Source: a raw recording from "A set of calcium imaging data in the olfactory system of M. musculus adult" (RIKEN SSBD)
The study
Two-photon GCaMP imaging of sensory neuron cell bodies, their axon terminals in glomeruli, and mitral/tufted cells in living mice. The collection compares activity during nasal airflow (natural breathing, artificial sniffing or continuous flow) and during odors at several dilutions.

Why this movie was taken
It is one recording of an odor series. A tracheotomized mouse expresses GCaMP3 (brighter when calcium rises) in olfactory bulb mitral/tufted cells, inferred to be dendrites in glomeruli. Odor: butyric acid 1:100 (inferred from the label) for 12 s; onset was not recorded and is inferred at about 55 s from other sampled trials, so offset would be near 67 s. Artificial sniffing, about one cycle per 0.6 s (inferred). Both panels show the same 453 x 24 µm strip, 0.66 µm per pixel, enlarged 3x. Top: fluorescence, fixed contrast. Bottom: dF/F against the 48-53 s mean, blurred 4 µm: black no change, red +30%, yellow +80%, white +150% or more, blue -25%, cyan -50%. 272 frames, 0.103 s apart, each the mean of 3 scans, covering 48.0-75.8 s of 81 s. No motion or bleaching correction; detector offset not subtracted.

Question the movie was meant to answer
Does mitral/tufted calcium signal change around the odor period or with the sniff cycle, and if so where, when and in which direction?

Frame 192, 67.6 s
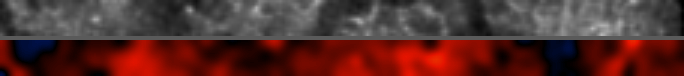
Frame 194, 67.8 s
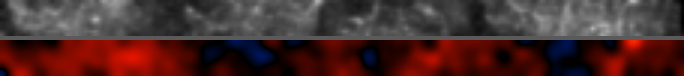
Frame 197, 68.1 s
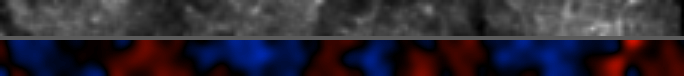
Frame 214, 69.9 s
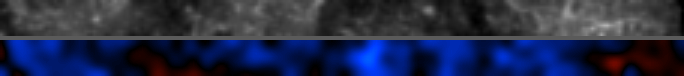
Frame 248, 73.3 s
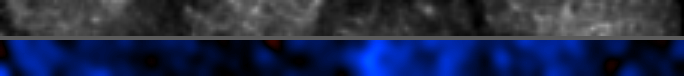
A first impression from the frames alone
The glomerulus most strongly driven by odor nearly loses its airflow rhythm for more than 8 s after odor. Notes and traces: the central patch pulses about 9% per sniff before odor and about 20% late in odor, but only about 1-2% afterward. It settles about 14-17% below its pre-odor mean. The endmost patch still swings about 10% per sniff over the same period. The summary reports the same result in three repeat trials. Established: peripheral adaptation and presynaptic inhibition can both outlast an odor. Inference: odor and airflow drive may share a stage that stays depressed in this glomerulus, so a strong odor would leave a glomerulus-specific after-effect on mechanical signalling. Tuft inhibition or an afterhyperpolarization could contribute.

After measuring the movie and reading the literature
After odor, one glomerulus nearly stops following airflow
In one imaged strip of a mouse's smell center, one strongly odor-excited cluster of output-neuron fibers lost about four fifths of its pulsing with each puff of air for at least 8 seconds after a 12-second odor, in all four trials examined, while clusters to its left kept most of theirs and those to its right lost about half.

The deciding controls are missing: no odorless-air trial, z-stack, airflow log or sensory-terminal recording could be opened. What follows rests on four repeat trials of one field, apparently one mouse.

Mitral/tufted dendrites here brighten with every artificial sniff before odor. During butyric acid the central patch brightens strongly and its rhythm doubles. When the odor response ends, the rhythm collapses within about one cycle and stays small to the end of the movie, about 8 s later.

In the main movie the fitted swing is 19.7% of baseline before odor, 43.5% late in odor and 2.2-3.4% afterward; the left endmost patch goes 25.7, 23.2, then 19.1-16.8%. In 4 of 4 trials no post-odor window in the central patch (1-8%) reaches any pre-odor one (13-26%). On average it keeps 0.19 of its rhythm, the left patches 0.74-0.87 and the right ones 0.44-0.48. The loss is therefore graded, not exclusive, and not total: a weak peak at the sniff frequency persists. It has recovered by each next trial.

Artefacts do not account for it. Neighbors pulse at the same period, so air still flowed. There is almost no lateral shift, and a landmark inside the patch keeps its size and nearly its contrast. Both display panels agree, clipping is negligible, and the averaging is the same before and after odor. Small blocks show no antiphase cancellation, and an injected rhythm is recovered. Columns at baseline brightness just after odor still swing only 2-7%, against 16-20% before, which argues against a sensor floor.

The interpretation is only partly supported. A local after-effect on airflow-locked calcium is seen. A stage shared by odor and mechanical drive is untested: dendrites cannot separate weaker sensory input from inhibition of the output cells. Input reduction is slightly favored by related work. Three measurements count against the simple story: the right patches also lose half and the left endmost a quarter; a dim strip with similar fractional odor response keeps 0.68; and outside the central patch odor strength predicts nothing in 4 of 4 trials. The baseline fall of about 15% is specific to the main trial; elsewhere it is 9-10%, less than in a neighbor.

The nearest paper opened, PMC4585128, shows minutes-long glomerular habituation to odor. What remains new is the airflow rhythm as the thing lost, its size, its difference between adjacent patches and its abrupt start. The probable source, Iwata et al. 2017, could not be opened and may plot these trials. I score it as a robust new case of a known kind.

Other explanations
1. Focal-plane shift, about 3%. Against: landmark in C unchanged, zero x-y shift after odor except 1 px in CR of recording 9 (1 px in C during odor, main), neighbors stable, same moment in 4 of 4. For: image correlation is lowest in C (0.75-0.89); no z-stack.
2. Airflow weakened at odor offset: about 3% as sole cause, perhaps 30% as contributor to the general decline. Against sole cause: L keeps 0.74 and the period is unchanged; no airflow log.
3. Bleaching, about 1%: cannot stop a rhythm within one cycle and recover by next trial.
4. GCaMP3 nonlinearity: about 3% as sole cause, about 25% as contributor late in the recording, when C is dim; brightness-matched columns argue against it.
5. Normal slow mitral pauses (PMC4254087: >100 s bursts and silences, asynchronous between adjacent cells), about 2%: this is locked to odor offset in 4 of 4.
6. Lingering odor masking the rhythm, about 2%: odor strengthened C's rhythm.
7. Antiphase averaging in the ROI: rejected; small blocks lose rhythm equally (0.16-0.27).
8. Processing: the movie is already a 3-scan mean at 0.103 s (about 6 samples per cycle), display-scaled and cut at 75.8 s. Averaging is identical before and after odor, so it cannot create the loss. Black clipping is negligible (at most 0.23% of C pixels) and both panels agree. The cut hides when the rhythm returns.

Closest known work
Nearest opened: PMC4585128 (selected passages). 30 s odor lowers later glomerular responses in GCaMP2 mice (M/T and juxtaglomerular cells) to about 70% at 1 min, cross-habituates, recovers by 6 min, attributed to sensory-neuron adaptation. Same: glomerular after-effect of odor on other input. Left as new: the tested input is airflow without odor, the loss is about four fifths, differs between adjacent patches, and begins within about one sniff of odor offset.
PMC8059884 (passages): M/T suppression nearly always accompanies reduced glutamate input; no post-odor airflow rhythm in passages read.
PMC3027679 (passages): airflow alone drives respiration-related M/T firing; no post-odor loss in passages read.
PMC3432043 (passages): respiration-locked spiking reflects afferent input more than excitability; no post-odor test found.
PMC4254087 (passages): spontaneous long bursts and silences, not odor-locked.
PMC13116878 (passages): airflow contributes to basal activity; measured minutes, not seconds, after odor.
PMC7378796 (passages): sniff-locking of sensory and M/T cells.
Not opened: Patterson et al. 2013 (cited in PMC8059884), recalled as odor after-images in M/T cells; a lead only.

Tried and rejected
Spliced or frozen frames: none (smallest frame difference 4.5 gray levels). Saturation: 0.03% of gray pixels. Brief pre-odor band artefacts near 52-54 s in some movies do not touch the post-odor period. Loss scaling with odor response: significant with C included in 3 of 4 trials, in 0 of 4 without C. Antiphase cancellation and detection failure rejected. Shift of the rhythm to another frequency rejected: the top peak stays at 1.66-1.70 Hz in 4 of 4. Brightness floor, landmark focus and display clipping checked. Odorless-air control unavailable.

